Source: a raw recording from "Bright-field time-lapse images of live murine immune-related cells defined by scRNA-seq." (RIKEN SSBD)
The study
The depositors filmed single live mouse cells in bright field, isolated them with an automated cell picker and profiled each by single-cell RNA sequencing, which gave its type. One set covers three lines (T cell, leukemia, hematopoietic progenitor), the other primary blood T and B cells.

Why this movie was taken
It is one recording of many in a collection pairing label-free images with sequencing-defined types, not chosen for any event. It shows one cell typed as the T cell line; the file name suggests the three lines were imaged as a mixture. Nikon Ti2-E, 20x, one focal plane, greyscale, no reporter; brightness is optical contrast and depends on focus. 30 frames, 1 min apart, 0 to 29 min. The field is a 32 x 32 µm crop, enlarged 4x (bicubic) to 0.08 µm per pixel, which adds no detail; contrast is fixed and no frames were dropped or averaged. The crop appears re-centred on the cell in each frame, so travel cannot be read. No treatment is recorded; genotype, medium, temperature and substrate are not given.

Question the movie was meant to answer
What do the outline, size and internal bright-field texture of this cell look like, and do they change from minute to minute over about half an hour?

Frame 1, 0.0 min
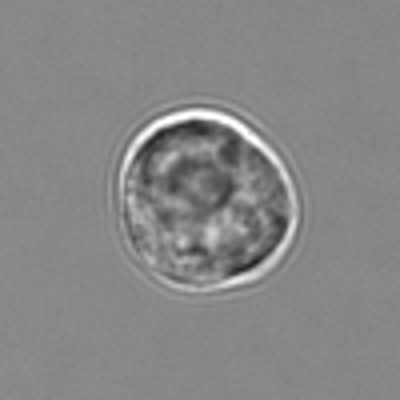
This is a single mouse cell, typed by sequencing as the T cell line. Its parts are a plasma membrane supported by a thin actomyosin cortex, a large nucleus with nucleoli, and cytoplasm containing mitochondria, vesicles and other organelles. Lymphoid lines generally grow in suspension, where cortical tension and internal pressure keep a cell nearly spherical. Local changes in cortex contractility or membrane attachment can flatten, bulge or polarise it within minutes. The recording asks how much outline, size and internal texture vary in half an hour without any recorded stimulus.

The cell now looks intact and rounded, with no lamellipod or uropod. Its edge is strongly refractile over the upper flanks but thin and faint along one lower flank, so the cell is probably shallower there or partly out of the focal plane. At roughly 14 µm across, it is about twice the diameter known for resting mouse T cells, as expected of a growing, cycling line. Its outline is not a perfect circle: one side is flattened and meets a blunt shoulder, so cortical tension or surface contact is probably uneven. A rounded domain about 5 µm wide lies off-centre and may be a large nucleolus or part of the nucleus, but no nuclear envelope can be traced with confidence. The coarser granules on the opposite side probably mark organelle-rich cytoplasm. No cleavage furrow or clear metaphase plate is visible, so nothing indicates division.

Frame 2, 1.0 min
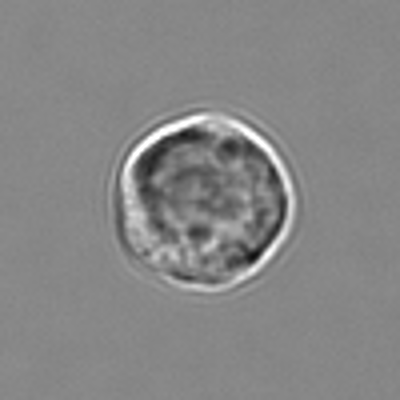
The cell's cortex has remodelled within one minute while its size has stayed close to 14 µm, so this is a change of shape with no clear change in volume. The smooth arc and blunt shoulder have given way to a faintly polygonal outline, with low corners joined by straighter stretches. Locally varying actomyosin tension or membrane-cortex attachment would do this in seconds to minutes, with no stimulus needed. A pale, finely granular band now lies beneath the membrane along one flank, perhaps a shallow cytoplasmic bulge pushed out beside the denser interior. No detached bleb or lamellipod has formed.

The interior has also reorganised. The 5 µm domain is no longer distinct, which weakens the earlier reading of it as one large nucleolus. A broader, smoother central area could be the nucleus, but its border is incomplete. A compact dark body near the cortex probably persists, and coarse granules remain on the same side. Organelle movement, rolling of a loosely attached cell or a small focus shift could each contribute.

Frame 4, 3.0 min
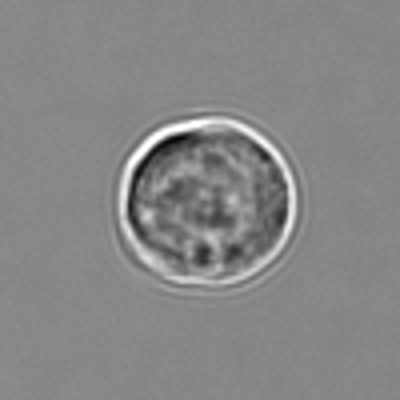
The T cell fills the pale flank with darker cytoplasm while its membrane stays where it was, so the local deformation is not clearly drawn back in. Over two minutes the pale granular band shrinks from a broad flank to a thin crescent, its remnant lying farther around the edge. The outline of that flank does not retreat, and ends level with or a few tenths of a micrometre outside its 1 min position. If the band was organelle-poor cytosol under lifted membrane, organelles have moved in under it and the cortex has re-formed in place. A change of focus or slight rolling could also narrow the band, because the edge brightens all round. The cell passes through a slightly oval shape, about 14.5 by 13 µm, then becomes rounder with faint corners, which argues against polarisation.

Inside, one compact dark body, roughly a micrometre or more across, can be followed with reasonable confidence as it shifts nearly 2 µm toward the cortex; a second now lies beside it. These could be vesicles, lysosomes or lipid droplets. The dark body near the opposite edge fades, perhaps by leaving focus. The nuclear border remains unresolved.

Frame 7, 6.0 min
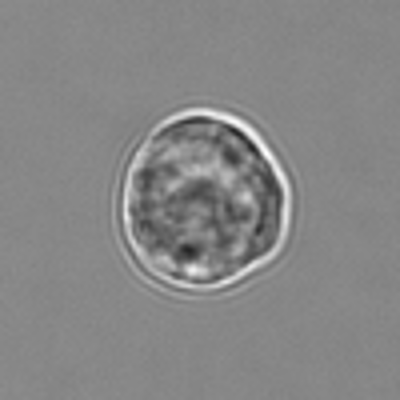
The T cell keeps deforming its cortex, so the rounding at 3 min was a pause rather than a return to rest. The outline becomes angular with a shallow basal dent by 4 min. At 5 min a low bulge appears on one flank, with a thin line running beneath the membrane. By 6 min the cell has pulled that flank in smoothly, by roughly half a micrometre or more, and has drawn in part of the opposite side as well. Below that second flank a rounded bulge remains, bounded by a straight stretch and a slight concavity. Its membrane has not moved out, so it stands proud mainly because neighbouring cortex contracted. A dark arc lies 1-2 µm inside it. In other blebbing cells, pressure pushes membrane away from weakened cortex, leaving old actin at the base until a new cortex pulls the bulge in. The arc could be such a remnant, or an organelle or nuclear edge.

The long axis has turned about 75° (now roughly 14.6 by 13.4 µm), and projected area is the same as at 3 min, suggesting redistributed cytoplasm rather than swelling; rolling could contribute. A round body seen at 4 min, its dark core rimmed by a pale ring, looks like a vesicle or droplet, and may be the dark body now near the cortex. No sustained front-rear polarity appears.

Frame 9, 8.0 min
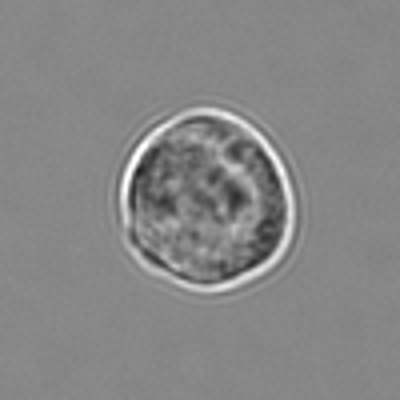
The T cell resolves one cortical bulge and may be loosening membrane elsewhere, so its weak spots look short-lived and do not settle into a front. By 7 min the straight flank and concavity beside the earlier bulge are softening. By 8 min that side is a smooth curve and coarse granules lie beneath it. The dark arc at its base is no longer distinct, consistent with an old cortex disassembling as cytoplasm mixes in, though focus could also hide it. On the opposite lower flank, a dark line several micrometres long now lies under 1 µm beneath a thinner edge, bounded by a slight notch. The membrane there has not moved out measurably since 7 min. If it has separated from the cortex, the cortex has drawn back beneath it, and a thinner or defocused edge could look the same.

One dark body near the upper cortex keeps roughly its place throughout, arguing against substantial rolling here. A pale curve about 3 µm inside the granular flank may follow part of the nuclear border; the dark bodies within could be nucleoli. The outline is slightly larger than at 6 min and its edge brighter, which points to focus and not to swelling.

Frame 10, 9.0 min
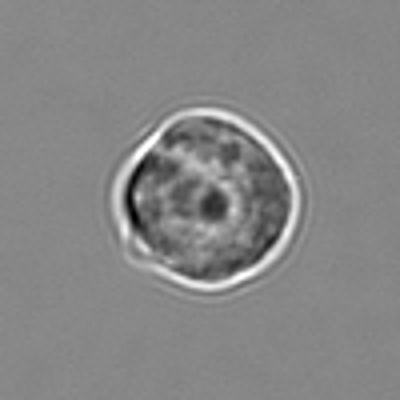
The T cell is still blebbing on the flank where membrane had begun to lift, but the bulge has changed shape instead of simply growing. The shallow 8 min lift has closed along its lower part, leaving a clear, granule-free pocket about 2 µm wide and 1-1.5 µm deep. A bright line crosses the pocket's base, probably the cortex or cytoplasmic edge it separated from. Just above, the flank has moved outward over a dark crescent roughly 5-6 µm long, perhaps organelle-poor cytosol under newly lifted membrane, though focus can darken such an edge. In other cells, blebs can spread around the cortex this way, detaching at one end while reattaching at the other.

Farther up, the cortex has straightened into a slight concavity, perhaps from local contraction. The dark body near the upper cortex has barely moved, so whole-cell rolling remains unlikely. A rounder, 2 µm dark body now stands out centrally in a partial pale ring, plausibly a nucleolus coming into focus.

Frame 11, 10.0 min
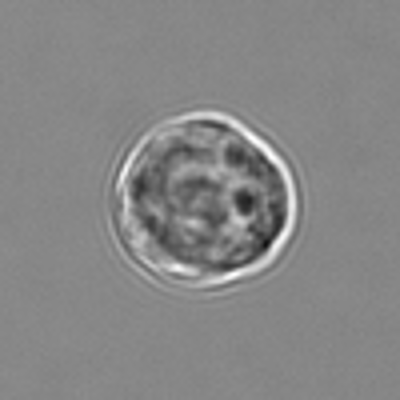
The T cell now shows a broad organelle-poor margin where the small pocket was, although its membrane has not pushed farther out. The pocket has been replaced by a shallow, pale, granule-poor crescent roughly 10 µm long and 1-1.5 µm deep, wrapping the lower flank. Bright line segments along its inner side probably mark the old cortex, the edge of the granular cytoplasm or part of the nuclear border. The flank that had moved out at 9 min is back in by half a micrometre or more, and the lower flank has not advanced, so the crescent widened inward, as granular cytoplasm withdrew from the edge. Membrane may have peeled sideways from the cortex, but blebs on Arp3-depleted T cells expand in about 19 s and retract in about 32 s (PMC7028084). The pocket could therefore have closed and a new detachment opened between these two frames.

The dark crescent above has gone and the concavity beyond it has rounded out, while the opposite upper flank has straightened, perhaps by local contraction. The edge is fainter all round, so the slightly smaller outline is probably a focus effect.

The dark central body appears to have moved 2-2.5 µm away from the crescent and looks more compact, while the one near the upper cortex stayed put. If it is the same body, this weakens my nucleolus reading and favours a mobile vesicle or droplet, although nuclear rotation or a focus change remains possible.

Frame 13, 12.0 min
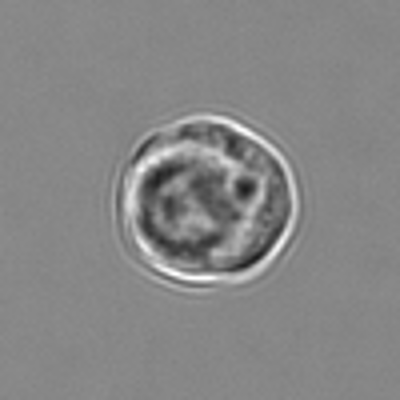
The T cell has refilled its clear lower margin with cytoplasm and, as the focal level changes, shows what is probably its nucleus. By 11 min the pale crescent is gone and dark granules reach the lower edge. The membrane there has not drawn in measurably, so organelles have moved up beneath it, perhaps as a new cortex re-formed in place. By 12 min the upper flank on the same side has drawn in by about 0.3-0.4 µm, leaving a shallow notch and a thin edge over a short dark crescent. That crescent is probably cytoplasm squeezed between nucleus and membrane, and nothing shows that the membrane has detached.

The interior now separates into a rounded compartment, roughly 8-9 µm across, with a pale, nearly continuous border and a darker rim just inside it. A granular crescent lies over its top and opposite flank. In another cell of this line from the same collection, a closed pale ring with the same dark inner rim marks a nucleus about 8.5 µm across, also off-centre, so this is very probably the nucleus. The thinner, fainter cell edge suggests a focus change helped reveal it. It sits against the recently refilled side. The dark body has moved only about 1 µm and sits at the compartment's margin, so it could be a peripheral nucleolus or a vesicle lodged in a nuclear indentation. No front or furrow is visible.

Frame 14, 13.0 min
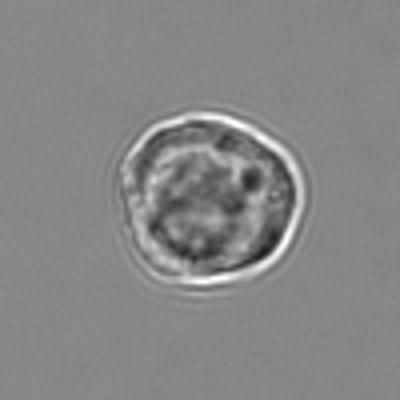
The T cell pushes its upper flank out by about 1 µm and fills it with cytoplasm in the same minute. The notch and short dark crescent of 12 min are gone, and a granular layer about 2 µm thick now lies between the nucleus and that membrane. Cytoplasm either followed the membrane quickly into a bleb or moved with a cortex that had relaxed. Just below, a thin, pale, organelle-poor strip follows a flatter, fainter edge, perhaps membrane lifting next, although focus could thin that edge too.

The rounded compartment persists at about 7.5-8 µm, which strengthens the nuclear reading. It no longer presses against the earlier bulging side: cytoplasm now separates it from the membrane there, so its off-centre position was partly temporary. The nucleus probably shifted by about half a micrometre as cytosol was redistributed around it. The dark body stays at its margin, displaced by under 1 µm, still compatible with either a nucleolus or a lodged vesicle. A ring-like granule about 1 µm across in the nearby cytoplasm is probably a vesicle coming into focus.

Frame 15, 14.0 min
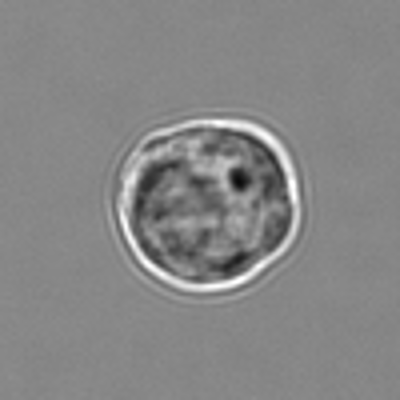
The T cell rounds out the shoulder beside the dark body by about 0.8-0.9 µm and closes the pale strip along its lower flank. Granular cytoplasm fills the new shoulder, and across the cell a rounded flank has flattened into a shallow concavity, probably through local contraction that helped push cytoplasm toward the shoulder. The lower flank has also moved out by about half a micrometre and is now a smooth, well-defined arc with granular material close beneath it. If membrane had lifted there, its cortex has probably re-formed and cytoplasm has filled in, although focus may have sharpened the edge.

A pale band 1-2 µm deep now crosses the opposite upper flank outside a dark arc. At 12 min the nuclear border looked the same, pale over a dark rim, and the membrane here has not moved out, so this is more likely the nucleus lying close under the flank than a new detachment. The compartment still measures about 8 µm, and its far side shows as a faint curve.

The dark body has shifted about 1 µm inward and looks darker and more compact, which slightly favours a vesicle or droplet, but focus could explain this contrast.

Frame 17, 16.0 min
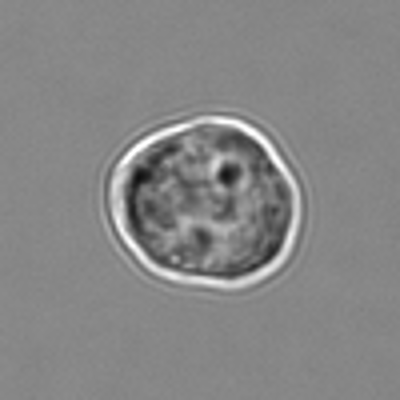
The T cell draws its upper flank in at 15 min and then stretches along an oblique axis by 16 min. At 15 min that flank is about 0.6-0.7 µm farther in, and a pale, granule-poor crescent up to about 2 µm deep runs roughly 10 µm along the side. Because the membrane there has not moved out, the crescent is either clear cytosol left as granules withdrew or the pale nuclear margin lying against the cortex. By 16 min that side has moved out by about 0.7-0.8 µm with dark, granular material close beneath it, and the flank diagonally opposite has moved out by up to 1 µm. Pressurised cytoplasm has probably pushed out both ends together, while the base and the shoulder beside the dark body drew in by about 0.4 µm, as local contraction would do. A sharper focus at 16 min may exaggerate the dark edge.

The opposite concavity rounds out by 15 min, and by 16 min the cell is angular, its opposite upper flank straightened and its base slightly indented. It measures about 15 by 13.5 µm, too small a change to establish swelling.

The compact dark body moves about 1 µm or less and gains a nearly complete pale ring, modestly favouring a vesicle or droplet. The nuclear border is again unresolved.

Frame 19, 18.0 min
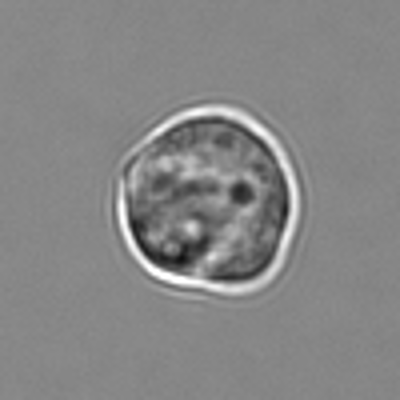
The T cell has given up the filled upper bleb and started another on the neighbouring lower flank, so weak cortex keeps shifting instead of becoming a stable front. At 17 min that lower flank is flattened, and a thin dark line runs beneath a pale margin, probably where membrane is just separating from cortex. By 18 min it is rounded out and holds a dark wedge of cytoplasm, ending at a shallow notch. The upper flank has meanwhile straightened to a sharp corner, perhaps through local contraction that helped push cytosol into the new bulge. The long axis has turned, now about 14.8 by 14 µm, again with no clear swelling.

Two pale, round bodies about 1 µm across within the wedge are probably vesicles. The dark body has moved about 1.5 µm and lost most of its pale ring, so the ring was partly a focus effect and supports the vesicle reading less. The wedge and this body lie on opposite sides and both shifted toward the base, which argues against simple in-plane rotation, but the cell may have tipped.

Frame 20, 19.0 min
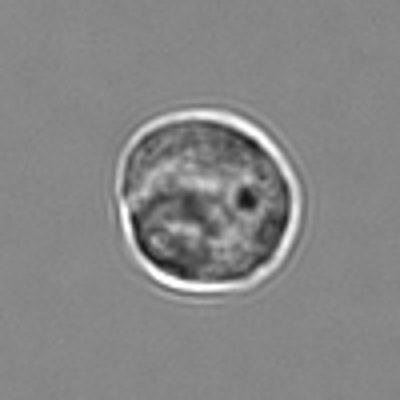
The T cell now pushes out the upper flank that was straight at 18 min, while the neighbouring lower bulge settles into an even curve. The flank has moved out by roughly 0.8 µm, rounding off its sharp corner, and meets the lower flank at a small new notch. Finely granular material already fills this bulge, so cytoplasm either followed the membrane within a minute or moved with a cortex that had relaxed. A pale curved band 2-3 µm inside could mark the old cortical boundary, but its pale line over darker material resembles the nuclear border seen at 12-13 min, so part of the nuclear edge is more likely.

The basal notch has smoothed out and the dark wedge has thinned to a crescent against the membrane, probably as its cytoplasm spread sideways. Across the cell, the upper and lower flanks have flattened slightly, perhaps through contraction. Diameter remains about 14.5-15 µm, favouring redistribution over swelling.

The dark body moved a little under 1 µm, making substantial tipping unlikely over this minute. It looks smaller and darker, with a partial pale ring again, so its identity remains open.

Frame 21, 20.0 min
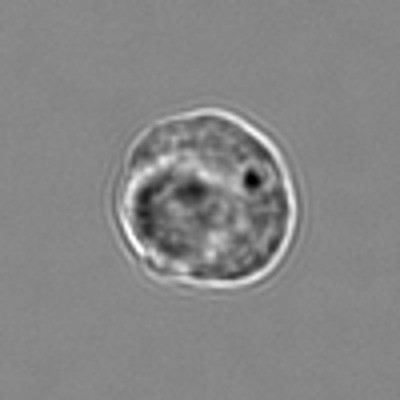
The T cell keeps the upper bulge as a shallow, granule-filled lobe and pulls in cortex near its base, leaving a small notched pocket there. The lobe's outer flank has flattened by about half a micrometre. Its edge is thinner and fainter, but so is the edge over much of the cell, so the focal level has probably changed. The pale band 2-3 µm inside is sharper and now runs down along the lower flank, with a beaded dark arc just inside it about 1-1.5 µm from the membrane. A pale border over a dark rim is how the nucleus appeared at 12-13 min, so the band is most likely the upper edge of an off-centre nucleus, its beaded rim perhaps heterochromatin. A former cortical boundary or a fold between lobes fits less well.

Below, a notch bounds a pale pocket roughly 3-4 µm long. It could be detached membrane filled with cytosol, but the outline there has moved inward, so cortex contracting beside it may have left it standing. The cell remains about 14 µm across, again favouring redistribution.

The dark body shifts about 1.5 µm away from the base. It is darker and has a clearer ring, but changing focus still leaves its identity open.

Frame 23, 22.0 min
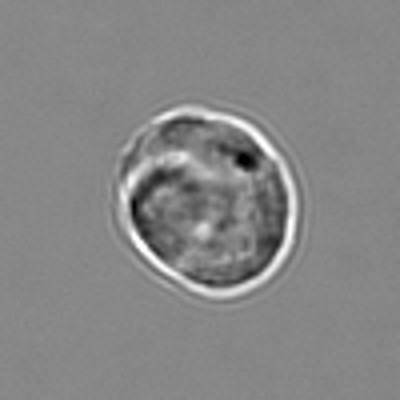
The T cell has closed the small basal pocket but keeps and extends its upper lobe, making this one of its longer-lasting protrusions. By 21 min the basal notch is gone and a thin dark line lies beneath a flatter margin. By 22 min that flank is straight, with granular cytoplasm close against it, as expected if a contractile cortex has re-formed. The lobe's upper flank moves out by about half a micrometre and the diagonally opposite flank by a similar amount, so the cell lengthens to 15-16 µm along the same oblique axis it has kept since about 19 min, without clear swelling. The lobe's far edge becomes faint and uneven, while its top fills with darker material, so its membrane may be slack or partly detached again, or out of focus.

The pale band has persisted since 19 min. In other cells, blebs expand for 10-30 s and retract over 1-2 min (PMC4632591), so a band that keeps its place for three minutes is more likely the nuclear edge than an old bleb base. The dark rim beneath it fits peripheral heterochromatin.

The dark body moves a little over 1.5 µm toward the upper cortex, mostly after 21 min, and gains a short dark tail while losing its ring. It may be a transported vesicle touching another organelle, though tilt or focus could contribute.

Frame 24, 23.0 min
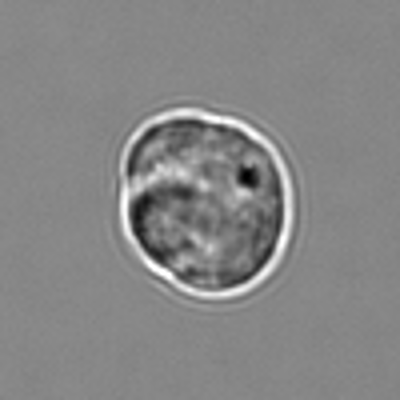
The T cell has firmed up its upper lobe without retracting it. The margin that was faint and uneven at 22 min is now a smooth, continuous curve with a thin dark layer beneath it, as expected if slack membrane regained a cortex, though tilt or a return to focus could also sharpen it. A shallow crease remains where the lobe meets the lower flank, and a small notch has appeared in the lower flank that was straight, probably through uneven contraction.

The pale band is now broken and patchy and lies about 1 µm closer to the base. The dark body moves about 1.4 µm in roughly the same direction, and a central pale spot may follow. This shared shift suggests bulk displacement of the interior or slight tipping of the cell, so independent vesicle transport is less needed to explain the dark body's movement. Its tail has gone, which weakens the idea of lasting contact with another organelle. Overall size is little changed.

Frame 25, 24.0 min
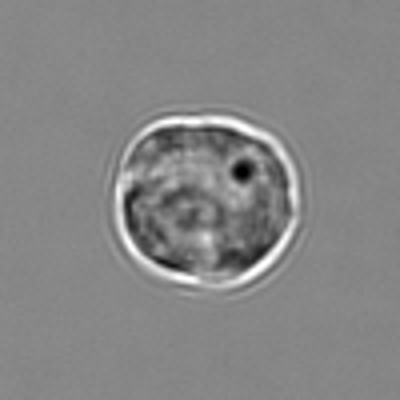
The T cell has redistributed its cytoplasm sideways and left a small clear pocket at its base. Its base-to-top length falls from about 15.5 to 14 µm while its width grows from about 14 to nearly 15 µm, so it loses most of its elongation without swelling. The top flattens into a slight dent and the basal flank opposite the lobe straightens over dark cytoplasm: both move in by half a micrometre or more as the two sides move out by a similar amount, which fits contraction across one axis. Between the lower flanks, a pale pocket about 3 µm wide and 1 µm deep lies outside a faint line. Since the base as a whole has moved in, membrane has probably been left behind as cortex pulled away from it. A low corner with a thin, faint edge on the far side may be a second weak spot.

The notch in the lower flank has gone, and the upper lobe merges more smoothly with the body. The pale band fades to patches. If it is the nuclear edge, the nucleus has tilted or drifted slightly out of the focal plane.

The dark body moves only about 0.6 µm, so substantial rolling is unlikely. It is now round and sharply dark, which fits a droplet or dense vesicle, though focus may contribute.

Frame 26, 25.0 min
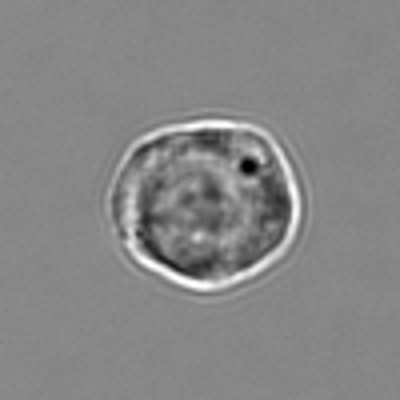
The T cell has closed its basal bleb and the faint far-side corner, and cleared granules from the flank below the upper lobe. Dark cytoplasm that touched that membrane at 24 min now stops at a pale line about 1.5 µm inside a thin edge, leaving a margin 7-8 µm long that holds only fine grey material and ends at a notch. The membrane there has not advanced measurably, so the organelles, or a cortex behind the membrane, have drawn back from it. That fits membrane peeled from its cortex, but the edge has also dimmed, so a shallower or tilted flank is possible. The flank below the notch has become slightly concave, perhaps through contraction. Width changes only from about 14.8 to 15.1 µm and height hardly at all, so nothing suggests swelling.

A rounded central compartment, about 8-9 µm across with a partial pale border, reappears and contains two or three dark patches. This supports the nucleus-with-nucleoli reading, helped perhaps by focus. The dark body moves about 0.7 µm and sits outside that border, favouring a cytoplasmic droplet or vesicle over a nucleolus.

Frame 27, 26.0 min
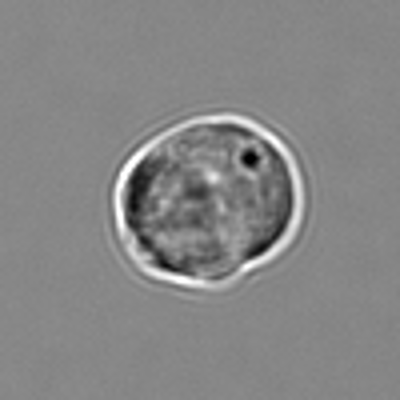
The T cell has retracted what remained of its upper lobe and pushed out the flank below it. The upper flank has moved in by about 0.6-0.8 µm since 25 min and is now nearly straight, while the slightly concave lower flank has rounded out by up to 0.8 µm, so cytoplasm has probably been squeezed from one to the other as the upper cortex contracted. Where only fine grey material filled the margin at 25 min, dark cytoplasm now lies close under a thicker, smooth edge, as expected if cortex has re-formed and organelles have moved in. In the newly rounded flank, a pale pocket 2-3 µm long separates the membrane from a broken dark line, probably the cytoplasmic edge or old cortex. At the base, a second low bulge about 3 µm wide meets a sharp notch under a thinner edge, probably another weak spot. Overall size remains near 15 by 13.5 µm, with the long axis now crossing the earlier one.

The central compartment's border has faded again, though dark patches remain inside, so the nuclear outline still depends partly on focus. The dark body moves only about 0.6 µm, making substantial rolling unlikely, and its nearly complete pale ring still fits a droplet or dense vesicle.

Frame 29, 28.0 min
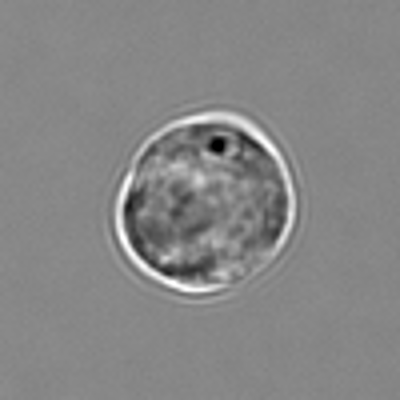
The T cell turns by about 30-35° between 26 and 28 min while closing both lower detachments. The dark body travels about 3 µm along the upper cortex, and the pale central spot, the internal texture and the outline's long axis all turn in the same sense by a similar angle. The whole cell has therefore probably rotated, perhaps as uneven contraction shifted a weakly attached cell, and independent vesicle transport is unnecessary. Rotation also accounts for part of the apparent shift of cortical features.

By 27 min the pale pocket is granular, the basal notch has gone and the outline is more angular. By 28 min dark cytoplasm lies against the lower flank, as expected if cortex has re-formed there. The straight upper flank rounds out slightly, by no more than about 0.3 µm, under a thin edge above a small notch, and already holds granular cytoplasm. Beside the base, on the far side, a pale, organelle-poor margin has an edge too faint to separate detachment from defocus. The cell is rounder, about 14.5 by 14 µm, so nothing suggests swelling.

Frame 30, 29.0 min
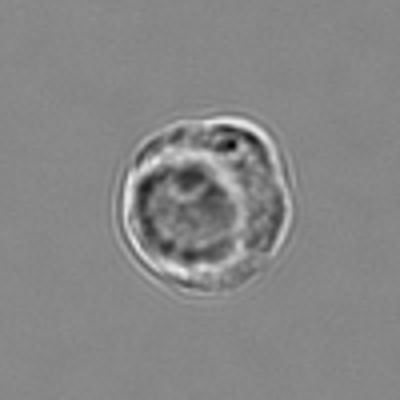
The T cell ends the recording with its nucleus most clearly resolved and its outline still irregular. A nearly closed pale border with a dark inner rim now encloses a compartment about 8.5-9 µm across, off-centre against the lower flank. The dark body and granular cytoplasm lie outside it, so it is very probably the nucleus and not a ring of old cortex. The 2 µm dark patch inside could be a nucleolus, and the dark material along the border heterochromatin. The whole cell edge has thinned and dimmed in the same minute, and the outline looks about 0.5 µm smaller in radius nearly all round. This points to a focus change or tipping, not to the nucleus forming or moving, nor to real shrinkage.

The upper flank remains behind its notch, while a rounded shoulder forms beside the dark body above a shallow concavity. The organelle-poor basal margin now meets a sharp notch, which would fit a bleb, but with the edge faint over so much of the cell defocus remains as likely. The dark body moves back about 1 µm, as the interior turns back by some 12°, and regains a tail, its identity still open.

Over half an hour, outline and texture changed from minute to minute, but size barely did (now about 14 by 13 µm), and no lasting front or division appeared.

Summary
In a rounded T-line cell, a contractile actomyosin cortex encloses pressurised cytoplasm. Where cortex weakens or detaches, membrane can bulge; where it contracts, flanks flatten and push cytoplasm elsewhere. This mechanism is known from other blebbing cells; here it is inferred from shape and texture.

The cell began nearly round at 0 min, became faintly polygonal by 1 min and then deformed repeatedly. A small clear pocket at 9 min was followed by a 10 µm granule-poor margin at 10 min, which refilled by 11 min without the membrane drawing in. Flanks moved out by up to about 1 µm within a minute, clearly at 13, 16, 18 and 19 min. From about 16 to 23 min the cell was mostly stretched along one oblique axis, with an upper lobe from 19 min. By 26 min the lobe had retracted, the opposite flank had moved in and the long axis crossed the earlier one. The whole cell probably turned by 30-35° at 26-28 min. No lasting front formed, and the cell did not divide. A nucleus, set off-centre, appeared intermittently, at 12-14, about 19-23, 25 and most clearly 29 min.

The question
The movie answers the question partly. Outline changes are clear: near-round at 0 min, notched with a pocket at 9, angular at 16, lobed at 23 and shouldered at 29. Size is steady within what can be measured: diameters of roughly 13-16 µm and a projected area varying by about 4%, which partly follows how sharp the edge is. This gives no evidence of swelling, but one plane cannot establish volume. Internal texture also changes each minute, from coarse granules at 0 min to a compact dark body at 16 and 23 and a bordered nucleus at 29. Much of this depends on focus, tipping and rotation, and how much is organelle movement remains unresolved.

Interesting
1. Flanks kept moving in and out without a stable front, and other cells of this line in the collection also change outline repeatedly, so this is not peculiar to one cell. It could be normal cortical turnover, failed polarisation or stress from handling or light. I am fairly sure of the shape changes, less sure that the pale margins are detached membrane, because several appeared while the outline stayed put. Blebs on Arp3-depleted T cells expand and retract in under a minute (PMC7028084), so frames a minute apart cannot follow a single bleb. Image membrane and F-actin together every few seconds, inhibit ROCK or myosin II, and vary light dose.

2. A compact dark body, followed with reasonable confidence from about 12 min, lay outside the probable nucleus at 25 and 29 min. It could be a lipid droplet, lysosome or dense vesicle; I am moderately sure it is cytoplasmic, but not of its type. BODIPY, LysoTracker and a nuclear dye would separate these.

3. The pale band at 19-23 min has the pale border and dark inner rim of the compartment seen at 12-14 and 29 min. In another cell of this line the same appearance marks a nucleus about 8.5 µm across throughout. The band is therefore probably the edge of a persistently off-centre nucleus and not a fold or old cortex, with moderate to good confidence. Hoechst or a lamin reporter with fast z-stacks would test it and distinguish nuclear movement from tipping.

